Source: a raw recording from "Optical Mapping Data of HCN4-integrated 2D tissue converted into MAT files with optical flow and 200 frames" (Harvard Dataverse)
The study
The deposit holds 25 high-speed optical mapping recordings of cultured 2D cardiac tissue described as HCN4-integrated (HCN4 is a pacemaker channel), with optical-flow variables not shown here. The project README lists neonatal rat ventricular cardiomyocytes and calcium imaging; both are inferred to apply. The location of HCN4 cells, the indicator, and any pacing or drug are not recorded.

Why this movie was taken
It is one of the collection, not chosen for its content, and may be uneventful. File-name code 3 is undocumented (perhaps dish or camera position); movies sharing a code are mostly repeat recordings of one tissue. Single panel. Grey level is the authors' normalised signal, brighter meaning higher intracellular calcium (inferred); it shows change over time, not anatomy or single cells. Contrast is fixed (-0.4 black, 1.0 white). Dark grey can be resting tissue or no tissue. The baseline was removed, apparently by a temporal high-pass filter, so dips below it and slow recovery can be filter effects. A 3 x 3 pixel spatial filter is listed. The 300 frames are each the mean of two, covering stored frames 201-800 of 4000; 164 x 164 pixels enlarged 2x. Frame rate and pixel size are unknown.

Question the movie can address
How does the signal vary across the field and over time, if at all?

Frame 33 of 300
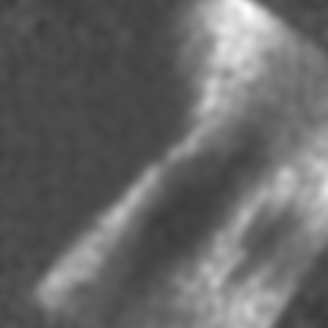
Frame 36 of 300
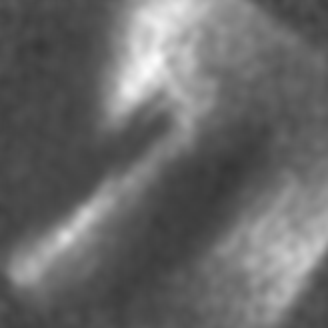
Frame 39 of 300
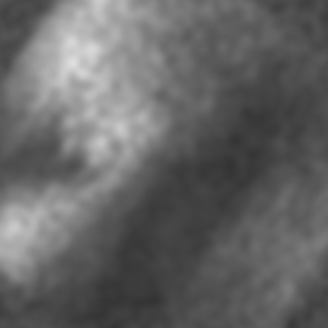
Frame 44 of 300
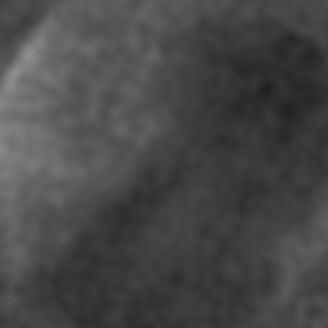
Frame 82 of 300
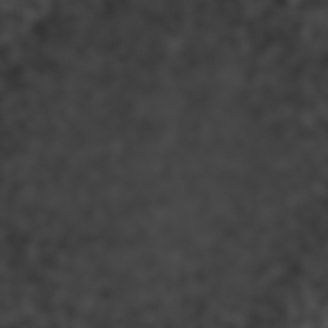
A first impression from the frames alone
The pacemaking focus lies inside a zone of slow lateral conduction and escapes mainly along one axis. Frames: all four beats start in the same small elongated patch (frames 18, 94 and 257; ring at 180). Each becomes a hollow ring stretched about fivefold along one diagonal (frames 26, 103, 180, 265), and the two flanks then creep apart slowly (frames 33, 110, 188, 274). Knowledge: the notes cite about 1.4- to 2.3-fold anisotropy for aligned neonatal rat cultures, and partial uncoupling can help a small pacemaker drive a larger resting load. Inference: the focus may succeed because its cells are laterally uncoupled or surrounded by less excitable cells, so a source and its insulating zone coincide. HCN4 cells, depolarising non-myocytes or local pacing could each underlie it; the movie cannot separate them.

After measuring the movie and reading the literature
Heartbeats start inside a dim, slow-conducting patch
In one sheet of cultured heart cells, 13 of 13 beats in three recordings began at the same small spot inside a dim patch where the calcium wave is slow, and in a fourth recording weak activity crept one way through the same patch in all 4 cycles seen; why the patch is slow is not known.

What cannot be tested comes first. There is no stain, voltage map or pacing, so these movies cannot say why the patch is slow, where the HCN4 cells lie, or whether the patch helps the focus to drive the sheet. All four recordings are probably one tissue.

What is seen is consistent. All 13 beats in three recordings begin at one spot, steady to about one pixel. It lies in a patch about 40 px wide where the calcium signal is two to three times smaller than around it, with similar resting noise. Across the fibre axis the wave moves at 1.2-1.4 px/frame within 20 px of the focus, then about 2.6 and 4.3 further out. That order holds in 13 of 13 single beats, whichever way arrival is timed. Pair averaging, smoothing and normalisation cannot make such delays, although normalisation may explain part of the low amplitude.

Two measurements go against the first reader's wording. Near the focus the active area is stretched only about 2.3-fold; fivefold appears later, once the tips have left the patch. The long axis is slowed inside it too. It is better called a generally slow patch in anisotropic tissue than a lateral insulator.

The reader asked what happens to waves arriving from elsewhere. Recording 1209 comes close to that test. The large wave sweeps round the patch and reaches its lower-left flank. Weak activity then steps through at about 1.1 px/frame and breaks out at upper right. The sequence repeats in 4 of 4 cycles, well above the background peaks. The patch is thus slow on a second rhythm, although its signal was weaker still in 1209, so its state may have differed.

Recording 1209 has two readings that are almost equally good. The patch may be the slow limb of a reentrant circuit. Or the usual focus may fire and escape late by one side: in 4 of 4 cycles activity pauses, then jumps to the usual focus site.

The principle is established. The nearest paper opened, PMC6864514, shows slow, weakly coupled pacemaker tissue driving rat monolayers better when coupling is reduced. Slow conduction with exit block and reentry is known in the sinoatrial node (PMC6981137). What is left as new is one example in a dish. The record does not describe it, no paper for the dataset was found, and the search covered open papers only.

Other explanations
1. Ordinary anisotropy plus start-up of a small source, no special patch. FOR: aspect 2.3 near the focus is ordinary. AGAINST: speed keeps rising well beyond the focus (13/13), the dim patch coincides, and rec1209 is slow there on another rhythm. About 10%. Fibre direction may change far out, so the far-field comparison is imperfect.

2. Optical or normalisation artefact. FOR: noise is lower centrally, so dF/F could be diluted. AGAINST: noise barely differs between patch and rim; two timing methods agree. For the slowness about 3%; for part of the low amplitude, possible.

3. Local stimulation. FOR: no stimulus record. AGAINST: drifting intervals, weak onset. About 5%.

4. Focal beats are unseen micro-reentry. FOR: rec1209 shows the patch can carry very slow activity. AGAINST: silence between beats, varying intervals. About 10%.

For rec1209: reentry with the patch as slow limb (about 50%) against the usual focus firing with a slow one-sided exit (about 45%). For reentry: activity is present at most lags and intervals are 88, 88 (only two). Against it: in 4/4 cycles there is a pause, then a jump of about 12-15 px that lands on the usual focus site at lag 46-48.

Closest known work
Nearest: PMC6864514 (opened), TBX18 pacemaker spheroids beside neonatal rat ventricular monolayers, Ca imaging. Same: pacemaker tissue conducts slowly (6.5 vs 10.9 cm/s) with less Cx43, and reduced coupling helps it drive the sheet; rotors in control cocultures. Differs: built source; no single patch in an anisotropic sheet shown in two rhythms in the passages read.

PMC6981137 (opened): human sinoatrial node under sodium-channel block; slow intranodal conduction, exit block, micro- and macro-reentry in a tissue that also paces. Differs: intact, drug-treated node.

PMC4244803 (opened): sinoatrial review; partial uncoupling protects the source, discrete exits.

PMC5877903 (opened): simulated pacemaker monolayers; anisotropy gives elliptical activation; no reentry.

PMC4637158 (opened): simulated reentry inside fibrotic patches acting as ectopic pacemakers.

PMC5644204 (opened): rat monolayers with progenitor cells; regional slowing plus injury current speed spontaneous rhythm.

Left as new: only the single-tissue example of one dim patch with a focus in three recordings and slow one-way transit in a fourth.

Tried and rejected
Hidden activity between beats in main, rec1232 and rec1228: none above reference areas, while the same measure detects it in rec1209. Residual post-beat glow in the patch fades without moving and is attributed to the baseline filter. Repeated frames: no identical consecutive frames. Fivefold anisotropy at the focus: rejected, about 2.3 there. Dependence on how arrival is timed: rejected, two methods agree in 13/13 beats. Early 'first' detections in a check (for example frames 90 and 254) lay near the field edge and were noise; removed by restricting the search to the zone. Smooth continuous transit in rec1209: not fully supported, since it pauses and jumps.

